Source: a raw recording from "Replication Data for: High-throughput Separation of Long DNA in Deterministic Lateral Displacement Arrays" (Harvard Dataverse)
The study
The authors drive purified, dye-stained DNA of several lengths by pressure through PDMS micropillar arrays (deterministic lateral displacement), in which objects above a critical size are expected to be shifted sideways as they travel. They vary DNA length, concentration and flow speed. There are no cells or enzymes.

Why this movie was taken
It is one of many recordings, one per pressure, used to measure where DNA of each length lies across the channel at the array's inlet and outlet. Here the sample is 5 kbp DNA at 327 µg/mL, the higher of two concentrations (about 0.64 of the overlap concentration), at 2000 mbar; mean speed in the gaps is about 16 mm/s. The buffer is 5x TE with 3% beta-mercaptoethanol and Pluronic, at 22 °C. The view is the outlet region. Sample enters along one side, beside DNA-free buffer; flow runs bottom to top (inferred). Grey is widefield fluorescence of YOYO-stained DNA; pillars (pitch about 18 µm, gaps 2.8 µm, row shift 1/50) are unstained. 10x, 1.6 µm/pixel; 197 frames, 101.7 ms apart, 0 to 19.94 s, the whole recording; exposure 100 ms. Moving DNA is motion-blurred and apparent pattern motion may be aliased. Contrast is fixed, gamma 0.7. When flow started is unknown.

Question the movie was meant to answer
How is the DNA distributed across the array near its outlet under these conditions, and does that distribution change during the recording?

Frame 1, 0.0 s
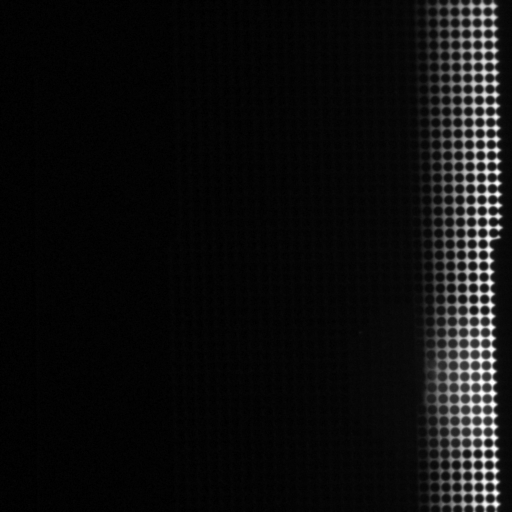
The system is a crowded solution of 5 kbp DNA coils pushed through a pillar lattice. The stated overlap fraction implies overlap near 510 µg/mL and hence a coil roughly 0.3 µm across, below the critical size of about 0.6 µm I estimate for these gaps and this row shift. Sub-critical coils should zigzag with the mean flow, whereas larger ones should be bumped along the tilted columns. Here the coils are near overlap, and the gap shear probably stretches them, so interactions, deformation and flow could all alter displacement. The recording asks where DNA ends up and whether that pattern is stable.

At the first exposure, DNA already fills a band about seven columns wide. YOYO signal is strongest beside the sharp edge, presumably the channel wall, and grades down toward nearly DNA-free buffer. Between steps the wall leans with the pillar columns, so the band's alignment with the columns says little by itself about bumping; that needs the inlet profile or a place where wall and columns part. In one stretch upstream of the wall step, pillar interiors glow faintly, perhaps because DNA lies above or below them, or from out-of-focus light. Coils probably travel about 0.6 mm per exposure, most of this field, so this is a time-averaged concentration map; one frame cannot establish steady state.

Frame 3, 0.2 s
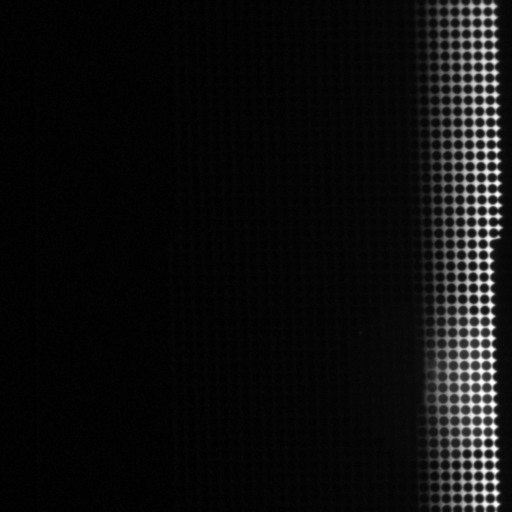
The DNA keeps its distribution while the molecules themselves are replaced. Over 0.2 s the band keeps its width, its sharp wall side and its graded buffer side, with nothing beyond frame-to-frame flicker. The stated 16 mm/s applies only in the gaps. Allowing for slower flow in the wider pores, I estimate a mean near 6 mm/s, or about 0.6 mm per exposure, so this 0.8 mm field probably refills about once in this interval. That fits a lateral profile held by steady supply and flow, although slower drift remains possible.

The faint glow over the pillars upstream of the wall step also stays put. There, the DNA band ends more abruptly on its buffer side, next to two pillars with blurred outlines. This probably reflects a fixed local feature, such as DNA or debris stuck there or a deformed pillar region, rather than a passing cluster of DNA.

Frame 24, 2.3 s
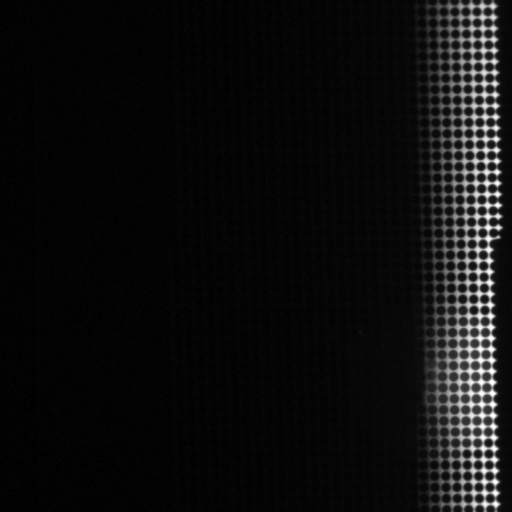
The DNA band holds its lateral distribution for another two seconds, long enough at my estimated mean speed for roughly 15 field lengths of fresh solution to pass. The wall-side maximum, the graded buffer side and the sharper upstream margin all stay in place, and the small brightness differences are no larger than the flicker. I see no progressive brightening on the pillars, so DNA is not visibly accumulating here. This supports a steady supply over this interval, but not yet over the whole recording.

A 5 kbp coil probably diffuses at only 1 to 2 µm²/s, so it would wander under 1 µm during a transit of about 0.13 s. The gradient, several columns wide, must therefore have formed largely upstream, by dispersion, displacement or both. The glow over the pillars is stronger toward the wall, tracking the DNA around them. That fits a thin DNA layer over or under the pillars, or spread light, better than isolated stuck clumps.

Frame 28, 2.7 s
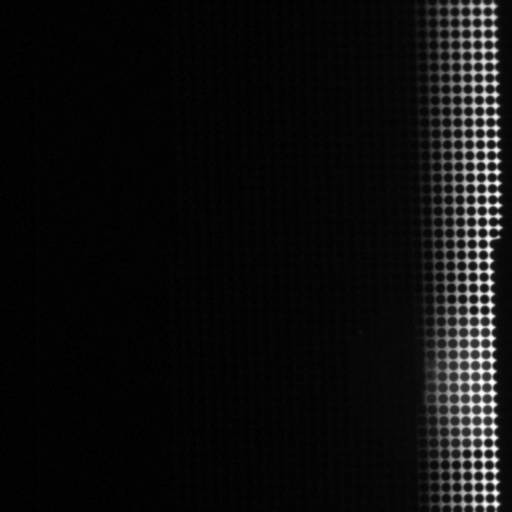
The DNA's lateral distribution does not visibly change over these 0.4 s, about three field transits at my estimated speed. The wall-side maximum and the graded buffer side hold, and the DNA around the blurred pillars upstream varies no more than the frame-to-frame flicker.

That quiet is informative, because this solution should be strongly sheared. From the stated speed and gap, I estimate shear near 10,000 per second. A 5 kbp coil probably relaxes in roughly 1 to 2 ms when dilute, and somewhat more slowly at this concentration, so gap shear should deform it strongly; but the trip from one pillar row to the next takes roughly 3 ms, and many coils could recoil substantially on the way. In other pillar arrays, the much longer λ DNA, at about four times its overlap concentration, forms moving concentration waves (PMC10893274). No bands or dense patches appear here, so any such instability is either absent, perhaps because these molecules are short and still below overlap, or fast enough to average out within each 100 ms exposure.

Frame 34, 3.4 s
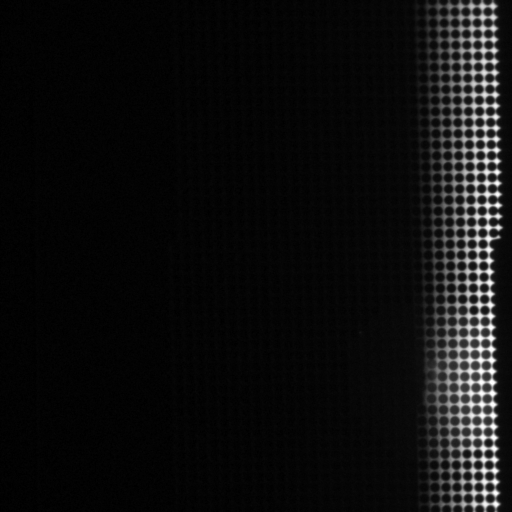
The DNA band stays laterally steady for another 0.7 s, roughly five field transits at my estimated speed. The graded buffer side is the better test, because the brightest wall-side pores, mainly in and beside the glowing stretch, reach the display's ceiling and could hide small concentration changes. On that graded side, DNA neither spreads into the buffer nor retreats, and the faint signal around the blurred pillars upstream only flickers. Fresh molecules are probably entering with nearly the same lateral profile, without detectable build-up on these pillars.

The missing bands also fit the balance between stretching and recoil. Comparing a relaxation time of a few milliseconds at most with the time to cross one pitch at the gap speed gives a Deborah number of only about 1 to 3. In triangular-pillar arrays, λ DNA began to form waves only at about 100 or more (PMC10603618). Geometry and concentration differ, so this is a guide rather than a threshold for this array, and rapid waves could still average out.

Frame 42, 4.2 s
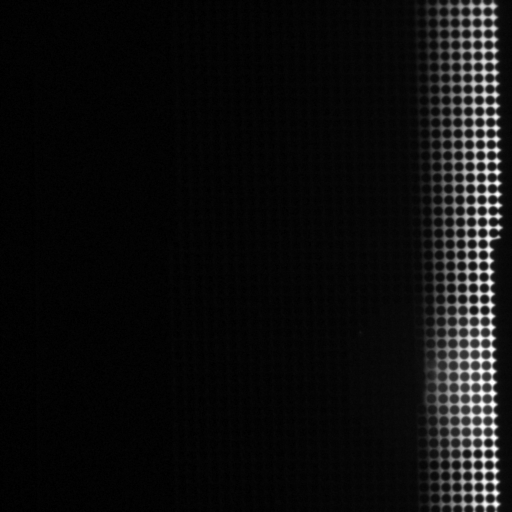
The DNA again keeps its lateral distribution, here through another 0.8 s or about six field transits at my estimated speed. Neither the graded buffer side nor the DNA around the blurred pillars changes beyond flicker, so steady replacement still fits.

The wall step offers a test of sorting that the steady picture makes trustworthy. There the wall moves outward by about one column, making room for a new column as the others tilt away. If all the DNA were bumped, it would follow the tilted columns and leave this new lane depleted. Instead, YOYO-stained DNA fills the gaps along the wall just downstream of the step. Diffusion is probably too slow to refill them so quickly, so many coils must follow the streamlines into the lane. The filling is not quite complete at first: the first two full pores carry about 10% less signal than their neighbours, whereas wall pores farther downstream carry about 4% more. Those pores are below the display's ceiling, so the shortfall is measurable. It leaves room for modest exclusion or partial bumping, although the odd shape of the corner could also dim them.

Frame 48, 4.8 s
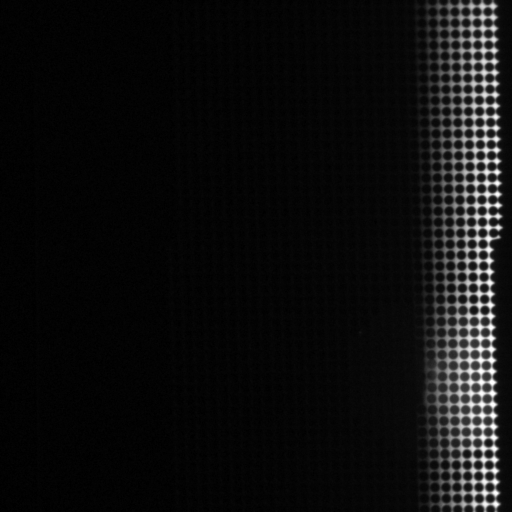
The DNA keeps the same lateral distribution for another 0.6 s, between four and five field transits at my estimated speed. The wall-side maximum, the graded buffer side and the filled lane downstream of the wall step all persist, with only flicker between exposures, so a steady supply of fresh coils still fits.

The faint glow over the upstream pillars also neither fades nor grows, and it has now lasted 4.8 s. Coils in the stream cross the field in about 0.13 s, too briefly to bleach much, whereas DNA stuck in place would be lit throughout and might dim, although the beta-mercaptoethanol probably slows bleaching. The constant glow therefore leans toward light from continually replaced DNA, either in a thin layer over or under the pillars or spread from the surrounding pores. A bleach-resistant stuck deposit, especially at the two blurred pillars, remains possible.

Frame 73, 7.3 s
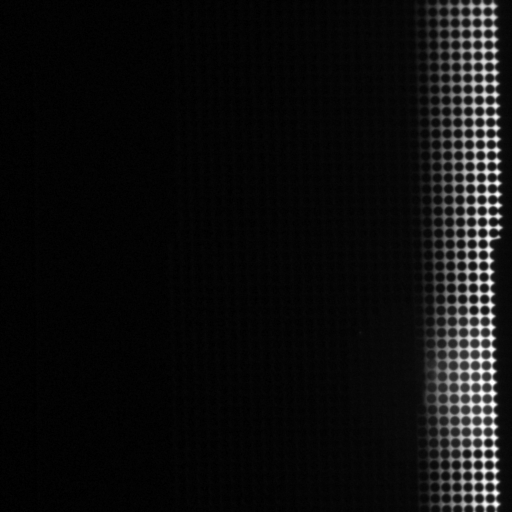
The DNA distribution holds for another 2.5 s, about 19 field transits at my estimated speed. Neither the graded buffer side nor the glow over the upstream pillars drifts beyond flicker, so supply remains steady and DNA does not visibly build up.

The glow's stable pattern now argues against one explanation I left open. At its upstream end, a few pillars nearest the wall stay dark although the DNA around them is among the brightest, while immediate neighbours glow across their whole faces. Light spreading from surrounding pores should brighten those wall-side pillars at least as much. The glow instead fills a sharply bounded, rounded patch about 230 µm across. A much fainter part reaches into the buffer, and the blurred pillars lie near its centre. That is the shape expected if debris at the blurred pillars props the PDMS up and pressure lifts the poorly bonded pillars around it, letting a thin film of DNA solution over or under them. In recordings of apparently the same stretch with dilute DNA at 500 and 1000 mbar the patch is similar, whereas at 20 and 100 mbar the glow stays close to the blurred pillars, which favours lifting by pressure over a stuck deposit. Some coils could then pass over pillars and escape sorting locally, but these frames cannot show whether the film flows.

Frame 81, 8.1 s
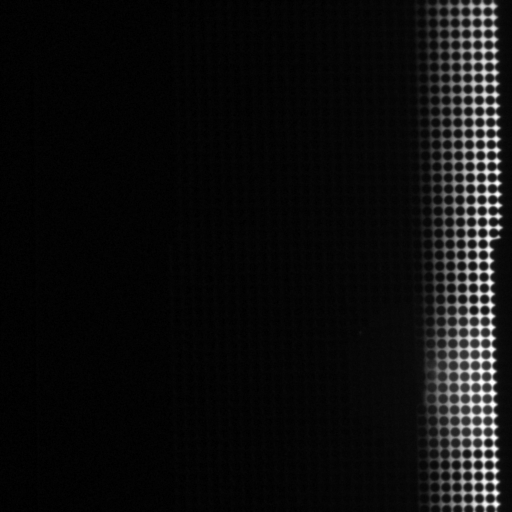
The DNA keeps its lateral distribution for another 0.8 s, about six field transits at my estimated speed. The wall-side maximum, the graded buffer side and the glow over the upstream pillars vary only by flicker, so steady replacement still fits, with no visible build-up.

The persistent shape of the buffer-side margin suggests how the local flow may be disturbed. Faint DNA reaches one column farther into the buffer just upstream of the blurred pillars, is cut off alongside them, and extends outward again farther downstream. Moderately bright DNA does the opposite: its boundary at a quarter of the maximum lies almost one column farther toward the buffer there, so the gradient steepens from both sides. I estimate a Reynolds number near 0.05, so viscous streamlines could draw together and then spread again with little mixing. A gap over the glowing pillars would lower resistance and could pull buffer and DNA inward this way. Partly blocked gaps at the blurred pillars fit less well, since they should push streams apart, although deeper, brighter pores in a lifted patch could account for part of the shift. Any of these would be a standing distortion rather than size-based sorting, so this stretch is a poor place to measure displacement.

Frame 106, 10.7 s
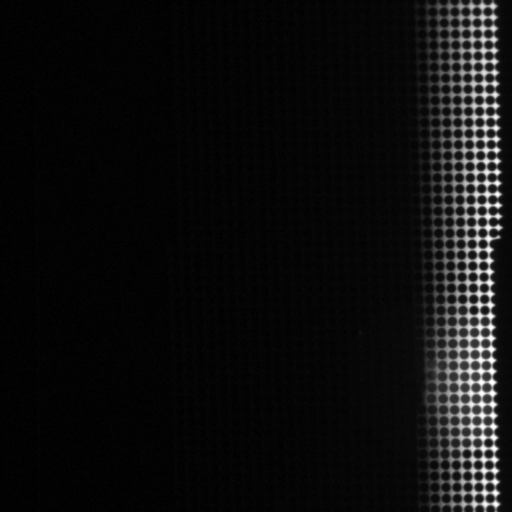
The DNA keeps its lateral distribution for another 2.6 s, about 20 field transits at my estimated speed, so the profile has now held for just over half the recording. The graded buffer side, the filled lane downstream of the wall step and the margin beside the blurred pillars vary only by flicker, with no sign of clogging or a failing supply.

The glow over the upstream pillars neither spreads to new pillars nor brightens, so if pressure has opened a gap there, it is not visibly widening. The glow also stays even across each pillar face: the pillar centres have kept the same brightness relative to their rims, to within about 0.5%, since the start. In 10.7 s a coil would diffuse about 5 to 6 µm, most of the way from a pillar's rim to its centre some 7.6 µm inside. A stagnant film would therefore be renewed only partly and late, and appreciable bleaching should have dimmed the centres at least for a time. They did not dim, so either the film is flowing or bleaching is slow; these frames cannot separate the two.

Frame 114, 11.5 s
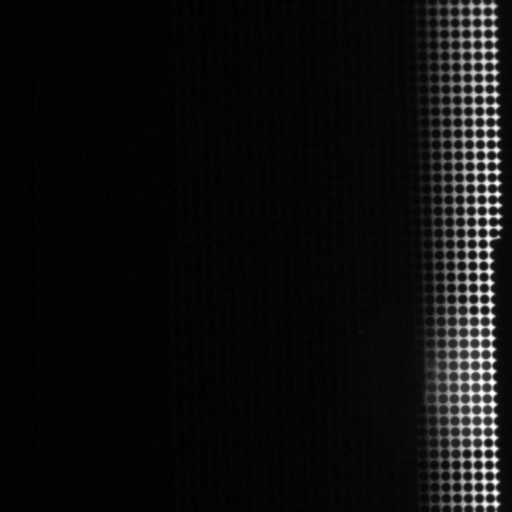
The DNA keeps its lateral distribution for another 0.8 s, about six field transits at my estimated speed. The wall-side maximum, the graded buffer side and the glow over the upstream pillars vary only by flicker, so fresh coils are still probably replacing those that leave, without visible build-up.

This stability does not itself reveal how strongly the coils are displaced. The view spans about 46 pillar rows, so with a 1/50 row shift even a fully bumped coil would move sideways by only about 0.9 column, or 17 µm, while crossing it. The buffer-side gradient is several columns wide and is distorted beside the blurred pillars, so it could easily mask partial bumping. Displacement accumulated over the whole array must therefore be judged against the inlet profile; the filled lane downstream of the wall step argues only against complete bumping.

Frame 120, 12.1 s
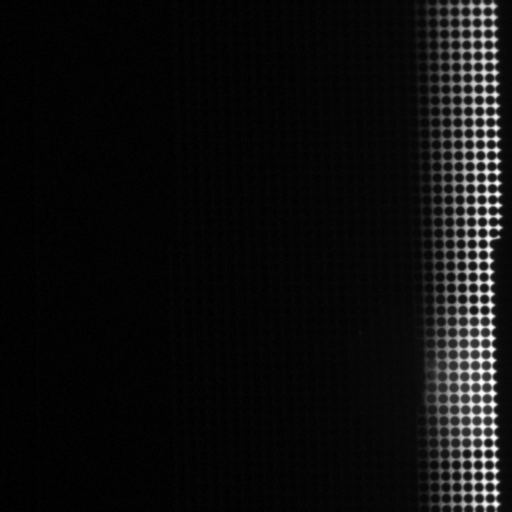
The DNA keeps its lateral distribution for another 0.6 s, between four and five field transits at my estimated speed. The graded buffer side, the filled lane downstream of the wall step and the glowing upstream pillars change only by flicker.

Part of that smoothness reflects crowding. At 327 µg/mL I estimate about 60 coils per cubic micrometre, or thousands in each pore per micrometre of depth. Random variation in coil number should be about 1% or less within a pore, and smaller still after averaging over an exposure and over many pores. The frame-wide signal varies by only about 0.1%, and distant stretches of the band tend to vary together, so the overall flicker probably comes from the lamp or camera, or from coordinated flow variation.

The coils, about 0.3 µm across by the overlap estimate, are clearly below my 0.6 µm critical size. That fits coils following streamlines into the filled lane, although stretching and crowding complicate the comparison.

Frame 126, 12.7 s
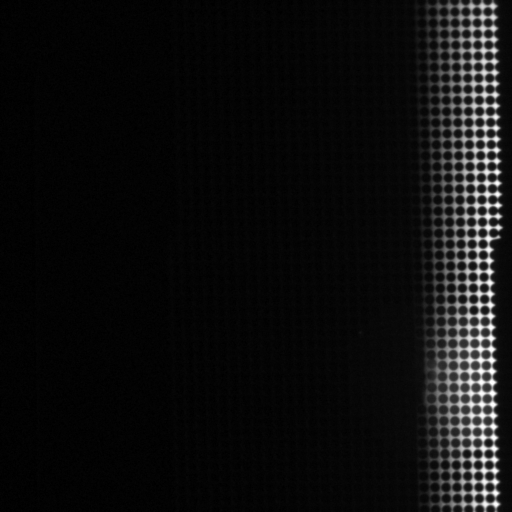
The DNA keeps its lateral distribution for another 0.6 s, between four and five field transits at my estimated speed. The buffer-side margin and each glowing pillar vary only by flicker, and the same wall-side pillars at the upstream end stay dark, so no further pillars appear to be lifting and DNA is not visibly building up.

The glow's brightness gives a rough measure of the supposed film. Allowing for the display gamma, glowing pillars beside the wall carry about 11% of the signal in the pores around them, rising to 16 to 20% toward the blurred pillars; pillars outside the patch show 3 to 5%, probably spread light. If the DNA concentration is equal, the film would be roughly a tenth of the local pore depth and thickest toward the blurred pillars, as expected of a patch lifted from there. Viscous conductance falls with the cube of thickness, but the ordinary path is also narrow, through 2.8 µm gaps. A film could therefore carry a minor but real share of the flow, depending on a channel depth I do not know. The inward draw suggested at 8.1 s thus remains plausible, though not shown.

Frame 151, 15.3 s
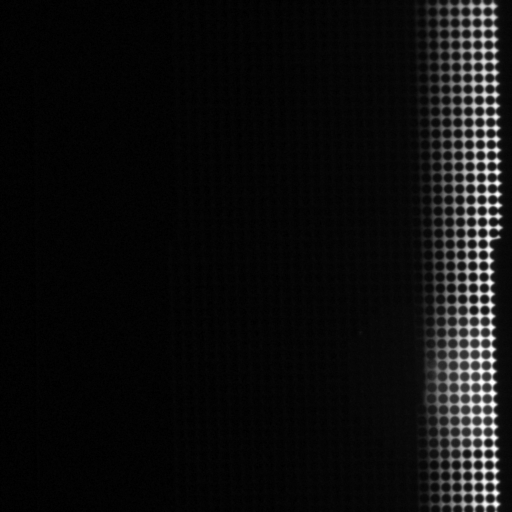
The DNA keeps its lateral distribution for another 2.6 s, about 20 field transits at my estimated speed. The graded buffer side, the filled lane downstream of the wall step and the faint DNA signal at the blurred pillars vary only by flicker, so I still see no build-up or new lifting of pillars.

The steady margin says more about the balance between streams than about speed. In viscous flow, the DNA stream's width depends mainly on how total flow is shared between sample and buffer. A progressive clog in one inlet, or a drift in the sample's DNA concentration and therefore its viscosity, should shift the margin; neither effect is visible. If one pressure drives both streams, however, a modest pressure change would speed or slow both and could leave this pattern nearly unchanged. The frames therefore support a stable flow split and supply, but cannot independently confirm constant velocity.

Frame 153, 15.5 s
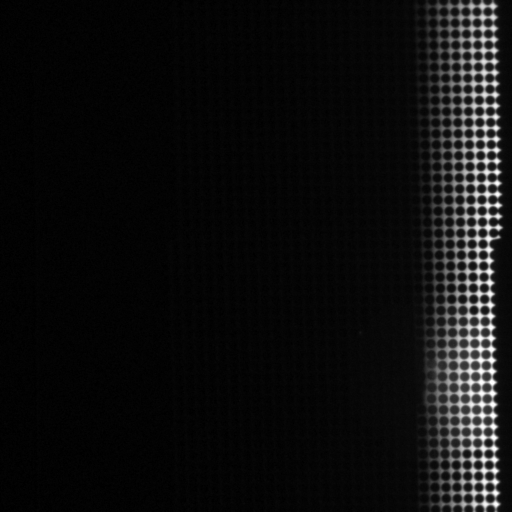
The DNA keeps its lateral distribution over these 0.2 s, only one or two field transits at my estimated speed. The graded buffer side, the glowing upstream pillars and the two blurred ones differ by no more than flicker, so this short interval adds little evidence against slow drift.

The steady wall-side edge shows where sorting can be read here. Between steps, the DNA's wall-side boundary leans with the pillar columns, and the step then resets it outward by about one column. Flow beside the wall must run roughly parallel to it, so in those stretches bumped and unbumped coils would probably travel almost the same way. Near the wall, the step is therefore where they should separate most clearly. The nearly filled lane there still argues against complete bumping, while partial bumping remains unresolved.

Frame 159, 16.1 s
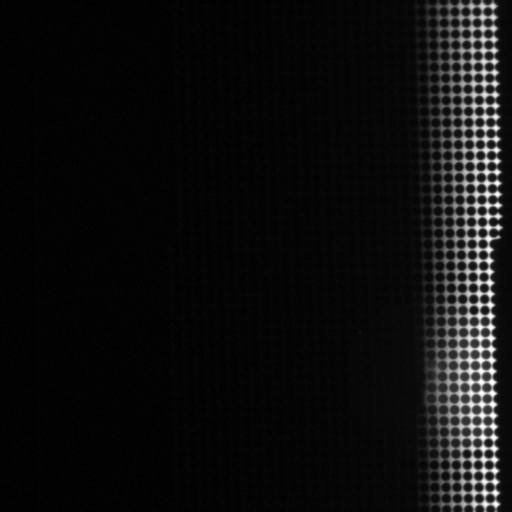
The DNA keeps its lateral distribution for another 0.6 s, between four and five field transits at my estimated speed. The graded buffer side, the glowing upstream pillars and the two blurred ones vary only by flicker, so steady replacement still fits.

The successive exposures also say something about the sample. Each lasts 100 ms of every 101.7 ms, so almost nothing can cross the field unrecorded. A large DNA aggregate would smear into a streak along its path, and one above the critical size should follow the tilted columns. No such streak appears in any exposure of this interval, even on the faint buffer side, where one averaging less than a thousandth of the brightest pores' signal should stand out. The DNA therefore probably travels mostly as dispersed coils, although small or dim aggregates could be lost in the averaged signal, especially near the wall.

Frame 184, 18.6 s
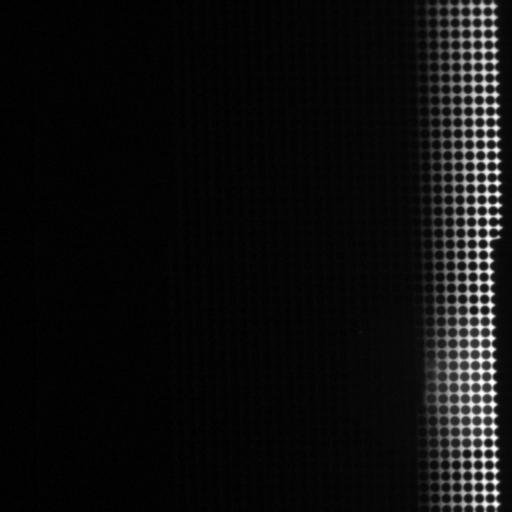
The DNA keeps its lateral distribution for another 2.5 s, about 19 field transits at my estimated speed. The graded buffer side, the two blurred pillars and the glowing pillars upstream vary only by flicker, and the pillar nearest the wall at the glow's upstream end stays dark, so the supposed film has not visibly spread to it.

The steady signal also bears on the device. PDMS swells under pressure, and slow creep would deepen the pores, so more stained DNA would lie in the light path. The unsaturated buffer side shows no progressive brightening, so any swelling had probably settled before recording, unless lamp fading offsets it.

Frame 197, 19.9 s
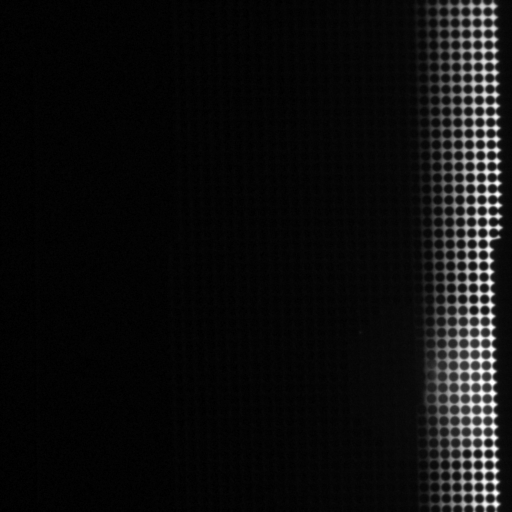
The DNA keeps its lateral distribution to the end of the recording. Over this last 1.3 s, about 10 field transits at my estimated speed, the graded buffer side, the filled lane downstream of the wall step, the glowing pillars and the two blurred ones vary only by flicker.

Across the 19.9 s, solution has probably been replaced about 150 times, yet the buffer-side margin has drifted by less than 0.1 µm, under 1% of a column, and the total signal by about 0.3%. The time-averaged answer is therefore a steady band, densest at the wall and fading over several columns into buffer, with a fixed local distortion beside the blurred pillars. Steady supply, little diffusion during transit and no visible fouling would explain this. The nearly filled lane argues against complete bumping, and the small estimated coil size fits that, but partial displacement needs the inlet profile. Fluctuations faster than the 100 ms exposure also remain untested.

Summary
Pressure drives dispersed 5 kbp DNA coils past a tilted pillar lattice, beside DNA-free buffer. Each coil probably crosses this outlet field in about 0.13 s, too briefly to diffuse even 1 µm sideways, so most of the lateral profile must be inherited from upstream. At 0.0 s YOYO-stained DNA already fills about seven columns, densest along the wall and fading into buffer. That pattern persists through every frame to 19.9 s with only flicker, while the solution has probably been replaced about 150 times. Where the wall steps outward, DNA nearly fills the newly opened lane: the first two full pores are only about 10% dimmer than their neighbours. Upstream of the step, pillars in a rounded patch about 230 µm across carry a faint, constant glow, and the buffer-side gradient is steepened beside two blurred pillars near the patch's centre; neither feature grows. Steady supply, a stable split between sample and buffer, and no visible fouling would explain this. I infer replacement from the stated speed, because individual coils are blurred within each exposure.

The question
The movie answers clearly for the time-averaged pattern, and partly overall. Near the outlet, DNA forms a wall-hugging band about seven columns wide, with a graded buffer side and a fixed local distortion upstream of the wall step. From 0.0 to 19.9 s the margin drifts by less than 0.1 µm and the total signal by about 0.3%; the 0.0, 10.7 and 19.9 s frames show this best. Small changes in the brightest wall pores, mainly in and beside the glowing stretch, could be hidden at the display ceiling, and fluctuations faster than 100 ms are averaged out. How far coils were displaced cannot be judged without the matching inlet profile, although the nearly filled lane argues against complete bumping.

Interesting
1. DNA nearly fills the lane just downstream of the wall step, so many coils probably follow streamlines rather than being fully bumped (moderately sure). The test can detect exclusion: in recordings of apparently the same stretch with tenfold more dilute DNA at 500 and 1000 mbar, the lane's first two full pores show only about a quarter to a third of their neighbours' signal. Why the dilute DNA is kept out more strongly is open; crowding, coil deformation or a local obstruction could contribute. Inlet profiles at both concentrations and matched pressures, compared with a small dye and with beads above the critical size, would test this.

2. Pillars glow inside a sharply bounded patch centred near the blurred pillars, while neighbours just outside it stay dark. A thin film over or under pillars lifted by pressure, propped up by debris at the blurred pillars, probably explains it (fairly sure): a similar patch appears at 500 and 1000 mbar, whereas at 20 and 100 mbar the glow stays close to the blurred pillars. The film may also draw the streams inward (unsure). Confocal sections, a pressure series with one sample and a DNA-free rinse would test both.

3. No concentration bands appear, although λ DNA at about four times its overlap concentration forms waves in pillar arrays (PMC10893274). Short coils may recoil between rows, with an estimated Deborah number of about 1 to 3 against about 100 or more for wave onset in a triangular-pillar array (PMC10603618), or waves may average out (sure only that no slow, large bands appeared). Millisecond or strobed exposures across DNA lengths and pressures would test this.

